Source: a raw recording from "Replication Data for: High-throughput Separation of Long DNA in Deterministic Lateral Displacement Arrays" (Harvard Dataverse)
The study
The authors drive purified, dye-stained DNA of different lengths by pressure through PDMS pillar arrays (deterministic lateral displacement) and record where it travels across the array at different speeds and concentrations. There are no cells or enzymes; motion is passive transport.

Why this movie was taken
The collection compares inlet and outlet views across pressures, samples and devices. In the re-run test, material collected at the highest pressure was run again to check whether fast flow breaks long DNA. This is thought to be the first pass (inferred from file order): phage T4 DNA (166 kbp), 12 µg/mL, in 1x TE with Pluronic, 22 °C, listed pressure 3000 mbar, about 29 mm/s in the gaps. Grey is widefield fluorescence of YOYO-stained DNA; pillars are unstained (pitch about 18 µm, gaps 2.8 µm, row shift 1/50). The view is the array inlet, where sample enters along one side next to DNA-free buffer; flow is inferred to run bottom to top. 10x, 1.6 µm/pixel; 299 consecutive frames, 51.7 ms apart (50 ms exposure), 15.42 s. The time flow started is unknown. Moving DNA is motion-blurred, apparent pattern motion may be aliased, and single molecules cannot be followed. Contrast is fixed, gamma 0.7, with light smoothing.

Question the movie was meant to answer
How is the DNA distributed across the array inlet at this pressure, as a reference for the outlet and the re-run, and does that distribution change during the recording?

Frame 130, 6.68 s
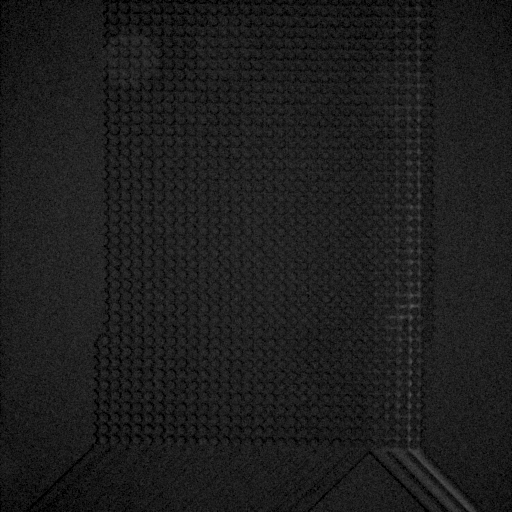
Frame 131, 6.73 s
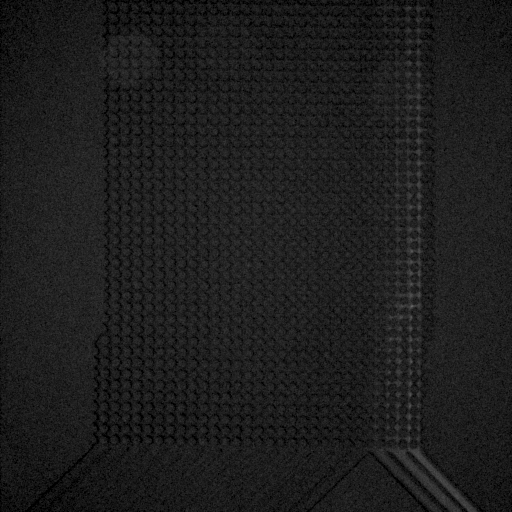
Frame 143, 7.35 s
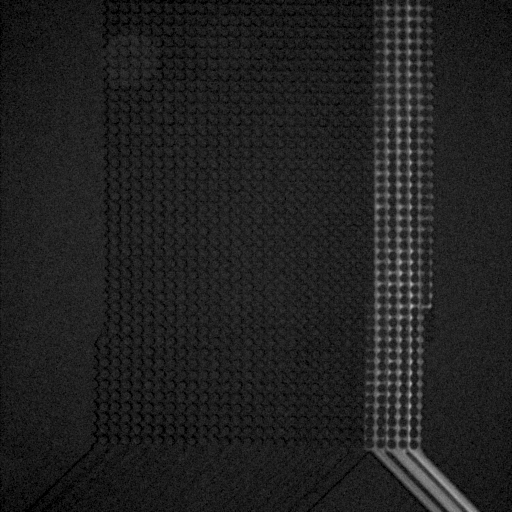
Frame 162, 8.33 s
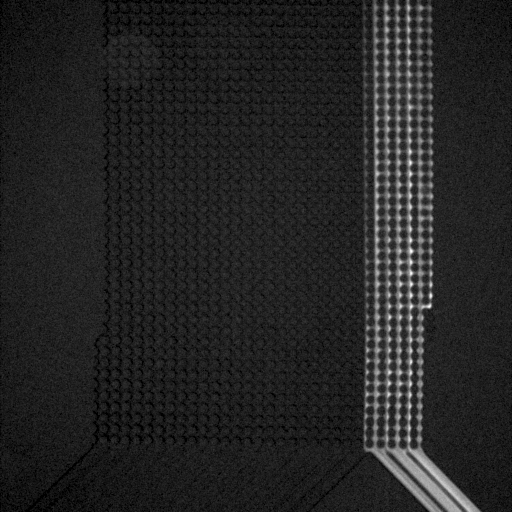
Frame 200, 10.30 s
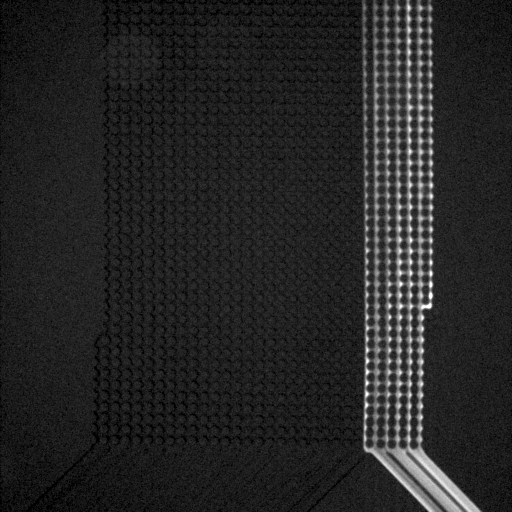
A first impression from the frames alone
The visible end of the edge lane moves downstream over about a second, far slower than the fluid, as its surviving fraction rises. Frames: at 7.35 s this lane vanishes before the far end (less than a tenth of its entrance signal), at 8.33 s about a third survives, and from about 9 s about half survives and then holds. The lane should be refilled every one or two frames at the listed speed, so a fade point taking about a second to cross the view is not simple travel of DNA. Inference: either coils leave the lane less readily as concentration rises (a move from zigzag toward bumping, or crowding), or slow near-wall fluid delivers DNA to the lane's outer edge last, and that edge is the last to be zigzagged out. The first would be concentration-dependent sorting seen within one run.

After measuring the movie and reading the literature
Edge lane lengthens as DNA first arrives
In this one recording, when DNA first enters the pillar array, the lane next to the clean buffer fades out early and then reaches further over about one second; late filling of the slow fluid along the feed wall is the likeliest reason, but a change in sorting with concentration is not ruled out.

The cause is not settled: no tracer control, steady-feed series or second movie was available, and the transport models I could test fit the curve only partly. What follows is one onset in one movie.

The movie catches stained phage T4 DNA arriving in a tilted pillar array. The lane beside the clean buffer at first fades out before the far end. Its far signal is 2-5% of the signal at the start of the tilted section at frames 141-144, 20% at 150, 38% at 162, and about 45% from frame 171 onward (block errors). Gamma, saturation and travel time do not produce this. The visible end does not glide: it sits near the wall jog until about frame 146 and has mostly left the view from 156.

The first reader offered two causes, retention as concentration rises or late delivery by slow near-wall fluid. I lean to the second, at about 55%. In an array whose lanes lean toward the buffer, DNA following the fluid leaves on the other side, so survivors are those that entered at the buffer side. That side is fed from the feed channel's wall. The layer next to this wall holds 15% of the stripe maximum at frames 141-145 and 87% at the end. DNA inside the lane moves about 0.8 px toward the buffer; in the close-up it hugs the sample side at frame 143 and wraps the feed tip at 290.

Several results speak against a simple form of this. After frame 171 the feed's edge-to-centre value rises about fourfold with no change in the ratio. Models built on the feed edge rise too early and reach R2 0.75-0.83; the lane's own left share reaches 0.73. Fluctuations did not reveal the routing.

Retention by concentration has the same difficulty: lane signal doubles after frame 171 and the ratio stays flat. During arrival, saturating fits to concentration and to edge filling are equally good (R2 0.94 each). A threshold effect finished before frame 171 is therefore not excluded. Nor is a shift of the sample/buffer boundary; a constant missing amount describes the whole curve best, far = 0.52 x (start - 28), R2 0.99, without naming a cause.

The source paper reports concentration-dependent displacement between runs, but no passage read describes this transient; Figures S2 and S3 could not be seen. Searches found no report of it. A small non-bumping dye in the same inlet would decide. I regard it as a probable filling transient, relevant when inlet references are taken, and of low wider interest.

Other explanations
1. Concentration-dependent move from zigzag toward bumping or crowding (about 18%). For: ratio fits a saturating function of lane concentration (Hill R2 0.94, n about 3.3), and the paper reports more displacement at higher concentration between runs. Against: feed edge/centre fits as well (0.939); ratio flat while lane signal doubles (124 to 278; rho -0.05, p 0.58; slope against the separate entrance signal 0.00014±0.00021). A transition complete by about 115-135 units would still fit. Lane 7, which receives DNA leaving lane 6, should lose supply if bumping set in; lane 7/lane 6 goes from 0.38-0.44 to 0.47-0.53. This is weak evidence, because the right wall layer also fills during that time.

2. Sample/buffer boundary inside lane 1 moves outward as pressure or feed viscosity settles (about 17%). For: explains a centroid shift, and a fixed missing amount (far = 0.52 x (start - 28)) is compatible with it. Against: the profile inside the feed, before any boundary, changes too. Not excluded; it may act together with the leading explanation.

3. DNA sticking to walls and pillars (about 4%). For: stripes brighten until about 12 s. Against: ratio is flat during most of that brightening. No flow stop, untested.

4. Another unresolved cause, such as depth-dependent filling near floor and roof (about 5%). Widefield cannot see it.

5. Display, saturation, focus or travel time (about 1%): checks in checks.

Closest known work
Nearest opened: PMC9611613 (source paper). Same device family and DNA, and concentration-dependent displacement, but between separate runs; what is left as new is only the description of one arrival transient in the buffer-side lane.
PMC12177873 (opened, passages): theory joining hydrodynamic chromatography and DLD; small particles zigzag along the channel axis and near-wall fluid is slow. Same ingredients; no DNA front or edge lane.
PMC5827740 (abstract and opening lines in search results only, not opened): viscoelastic fluids change the DLD critical size by about 40%; bears on rival 1.
PMC10603618, PMC10893274 (abstracts in search results only, not opened): concentration waves of DNA in pillar arrays, a different effect.
Searches in checks found no report of this transient.

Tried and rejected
Fixed non-negative weights from feed pixels, trained late and tested early: lane entrance test R2 0.97-0.99, far end 0.79; trained early and tested late, far end -2.9, lane entrance -0.28 to 0.22. That call used a wrong feed slope (0.78 instead of 0.97, corrected) and was not repeated with the right one.
Flux-weighted passive model with lane 1 taking 60-85% of the first stripe: wrong at both ends. Lane 1 sits over the feed tip, so its assumed share is doubtful.
Deblurred edge-share: R2 at most 0.83. Lane left-share: 0.72-0.73.
Onset correlations do not separate concentration (0.91), edge/centre (0.90) and centroid (-0.90). Fluctuation routing: no far-lane correlation above null.
Early centroids far up the lane (-1.6 px) rest on signals of a few units and were not used.

